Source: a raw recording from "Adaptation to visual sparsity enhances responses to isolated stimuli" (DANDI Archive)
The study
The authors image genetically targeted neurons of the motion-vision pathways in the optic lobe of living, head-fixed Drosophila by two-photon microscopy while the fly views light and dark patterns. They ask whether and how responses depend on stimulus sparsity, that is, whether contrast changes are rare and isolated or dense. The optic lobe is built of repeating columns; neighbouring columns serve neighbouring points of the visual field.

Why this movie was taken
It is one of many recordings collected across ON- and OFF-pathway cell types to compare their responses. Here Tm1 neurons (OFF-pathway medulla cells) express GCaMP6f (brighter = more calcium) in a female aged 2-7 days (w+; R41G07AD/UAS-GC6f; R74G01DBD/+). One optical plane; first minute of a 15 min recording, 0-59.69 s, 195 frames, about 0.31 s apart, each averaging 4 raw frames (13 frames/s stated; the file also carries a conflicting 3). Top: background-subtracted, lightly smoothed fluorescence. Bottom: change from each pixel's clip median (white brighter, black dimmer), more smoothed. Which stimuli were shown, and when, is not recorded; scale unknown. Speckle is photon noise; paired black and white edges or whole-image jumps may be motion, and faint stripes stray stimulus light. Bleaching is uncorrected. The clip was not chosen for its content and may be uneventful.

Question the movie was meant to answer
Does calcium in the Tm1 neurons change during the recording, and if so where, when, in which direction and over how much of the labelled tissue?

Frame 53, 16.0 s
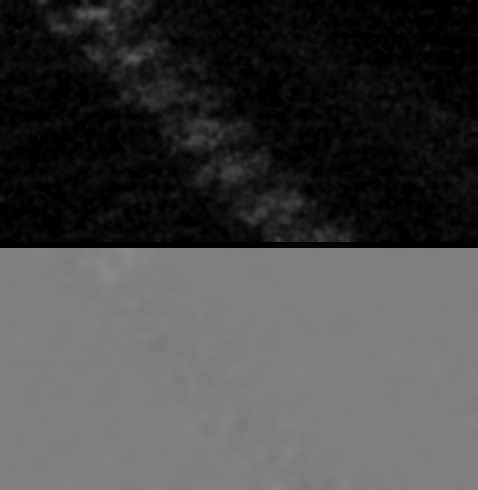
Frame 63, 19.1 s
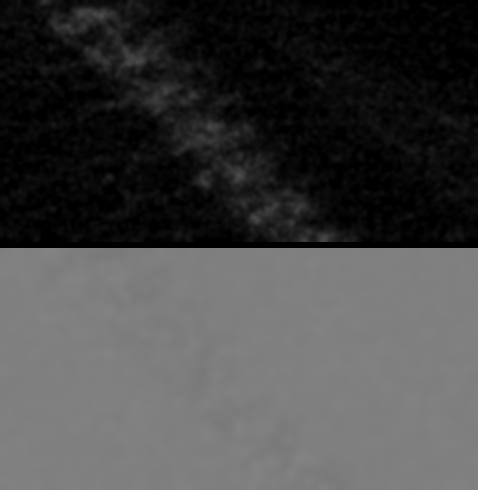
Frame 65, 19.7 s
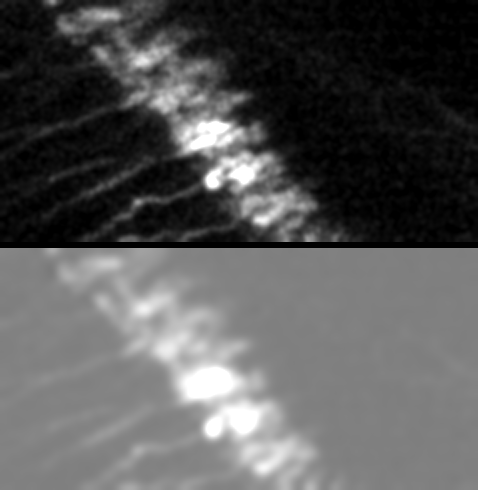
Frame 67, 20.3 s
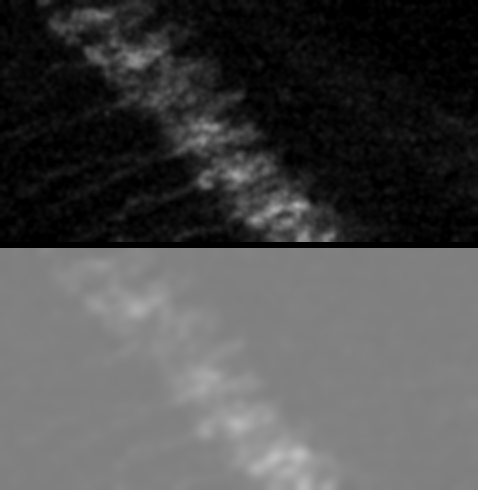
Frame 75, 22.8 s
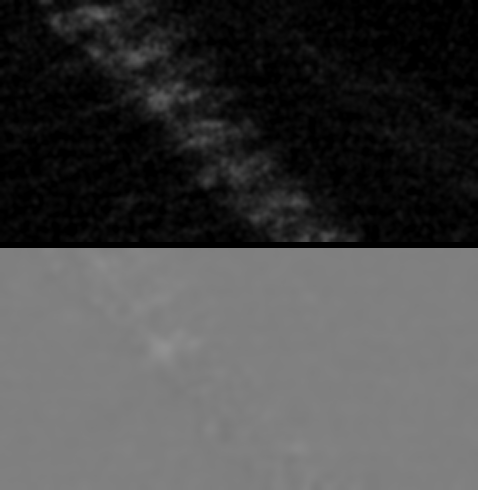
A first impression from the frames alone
One Tm1 column repeatedly keeps calcium longest after a broad response. Seen: apparently the same clump holds the clearest local excess, or one of the clearest, 2-4 s after several broad responses. It does so clearly at 22.2-23.7 s and 28.3-28.9 s, and faintly at about 10.2, 33.8 and 52.6 s, while most neighbours are near rest. The notes treated these as separate local darkenings, but recurrence at one place after sweeps in both directions suggests something fixed about this column or its visual point. After the 43.7 s sweep a different mid-band clump lingered, so the rule is not absolute. Inference: this column may have slower clearance, a more sustained input, weaker lateral inhibition, or a receptive field on a static contrast border that small eye movements keep re-crossing. Established: Tm1 is generally described as transient, so a reproducibly sustained neighbour among transient cells would be informative.

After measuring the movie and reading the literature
Late Tm1 flickers, not one slow column
One cluster of fly visual neurons was the last to stay bright after two of four large responses, but it often brightened anew rather than fading slowly and was not clearly last when what seems to be the same stimulus came round 24 seconds later, so a fixed, slower column is unlikely.

Tm1 cells are OFF-pathway relay neurons, one per column, generally described as transient. The claim was that one column keeps calcium longest after broad responses.

The decisive tests could not be run: eye position, the stimulus log, a receptive field and the remaining 14 minutes are missing. What remains is one fly, two stimulus cycles and 0.31 s sampling.

The bright spot is real. It stands at 0.71 and 0.62 dF/F three to four seconds after the 19.7 and 25.5 s sweeps, with neighbours at 0.02-0.16, and registration does not change this. Yet among the four large sweeps this clump is last in two, tied in one and not last in one. Its faint appearances near 10, 33.8 and 52.6 s are nearly matched or exceeded by other clumps.

It is not mainly slow fading. The clump brightens anew at 22.15 s while its neighbours fall, and climbs from 2.2 to 5.0 dF/F after the 25.5 s sweep as part of a second response of the upper band. Its decay constants lie within those of other clumps.

From about 13 s the movie repeats every 24.3 s (autocorrelation 0.89). An Mi1 recording from another fly peaks at nearly the same times, so the stimulus is probably scripted (inference). The large sweeps recur with nearly the same shape (r 0.95, 0.91). A fixed slow column should then linger each time. After 44.0 s it does not: 0.04 dF/F at 2-4 s, rank four, while the next clump toward the other end stays bright. After 49.5 s the result is mixed: it is second at 0.31 and ties for longest, though near zero by 52.9-54.5 s.

Evidence for something local about the spot should not be hidden. Four late windows peak on almost the same strip, and the 28-30 s pattern correlates moderately with the next cycle. A visual point often re-crossed by small eye movements would fit. Such movements shift receptive fields and excite visual neurons in head-fixed flies (PMC10103069), but gaze was not recorded and image shift does not predict the late rises.

So the seen part is trial-variable late reactivation, found in seven of eight clumps; its cause is untested. Frame averaging and smoothing cannot make a seconds-long excess in one clump, but a one-minute excerpt can make two instances look like a rule. The abstract does not report this, and the paper could not be opened. Published work finds Tm1 kinetics similar across columns, unlike Tm9 (PMC10882054); nothing here overturns that.

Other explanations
1. Fixed slow clearance in this column. For: last in 2 of 4 large sweeps and tied in a third. Against: tau within the range of others, fresh rises, and 0.04 dF/F (rank 4) after the 44.0 s sweep. About 0.03; tau from 3-6 samples at 0.31 s cannot exclude small differences.
2. Fixed sustained input or weaker inhibition. Against: same failure after 44.0 s. About 0.05.
3. Receptive field on a static border, re-crossed by eye movements. For: same strip in four late windows, re-rises, trial variability. Against: late focus elsewhere after 44.0 s; no border or gaze record. About 0.3, overlapping with the best explanation.
4. Stimulus differs between cycles. For: no stimulus log. Against: primary responses match at r above 0.9 and Mi1 shows the same clock. About 0.1.
5. Motion, noise or processing. Shifts of several pixels are real in three independent image regions. Averaging 4 raw frames and smoothing blur times by about 0.3 s and mix adjacent pixels, but cannot create a 2-4 s excess in one clump; the excess is also in unregistered data. The median-difference panel was not used for measurement. z-motion not excluded. About 0.03.
6. Several arbors within a clump, or out-of-plane processes in the single plane: not excluded. The one-minute excerpt itself could make a chance run of two look like a rule.

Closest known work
PMC10882054 (opened, passages; nearest): Tm9 kinetics and receptive fields vary between columns, and it cites earlier work that Tm1 and Tm2 kinetics are similar across columns and flies. Same: columnar OFF cells. Differs: this movie does not establish a stable outlier, so little is left as new beyond trial-variable late reactivation in Tm1, seen in one fly.
PMC10103069 (opened, passages): retinal saccades shift receptive fields and activate neurons in head-fixed flies. Same: a possible cause of late reactivation. Differs: electrophysiology of LC14/HS/VS, not Tm1 calcium.
PMC8371135 (opened, passages): Tm1/2/4/9 receptive fields by calcium imaging, sustained Tm9 against transient Tm4; no late Tm1 column events in the passages read.
PMC12672718 (abstract only): model of temporal filtering in optic-lobe columns.

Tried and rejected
Registration of axons and two band halves separately: agreeing x shifts, so motion is real, but the excess is unchanged. Late rises against image shift: no relation, and no positive control for gaze. Window and rank check over 9 events and 4 windows: weakened my first statement that the excess is absent one cycle later, because 2-4 s after 49.5 s clump 3 is still rank 2. Whole-pattern correlation for 28-30 s is moderate (0.44-0.63), against clean non-repetition. Two scripts crashed and were rerun. The automatic band axis for Mi1 was wrong; block ROIs used instead.

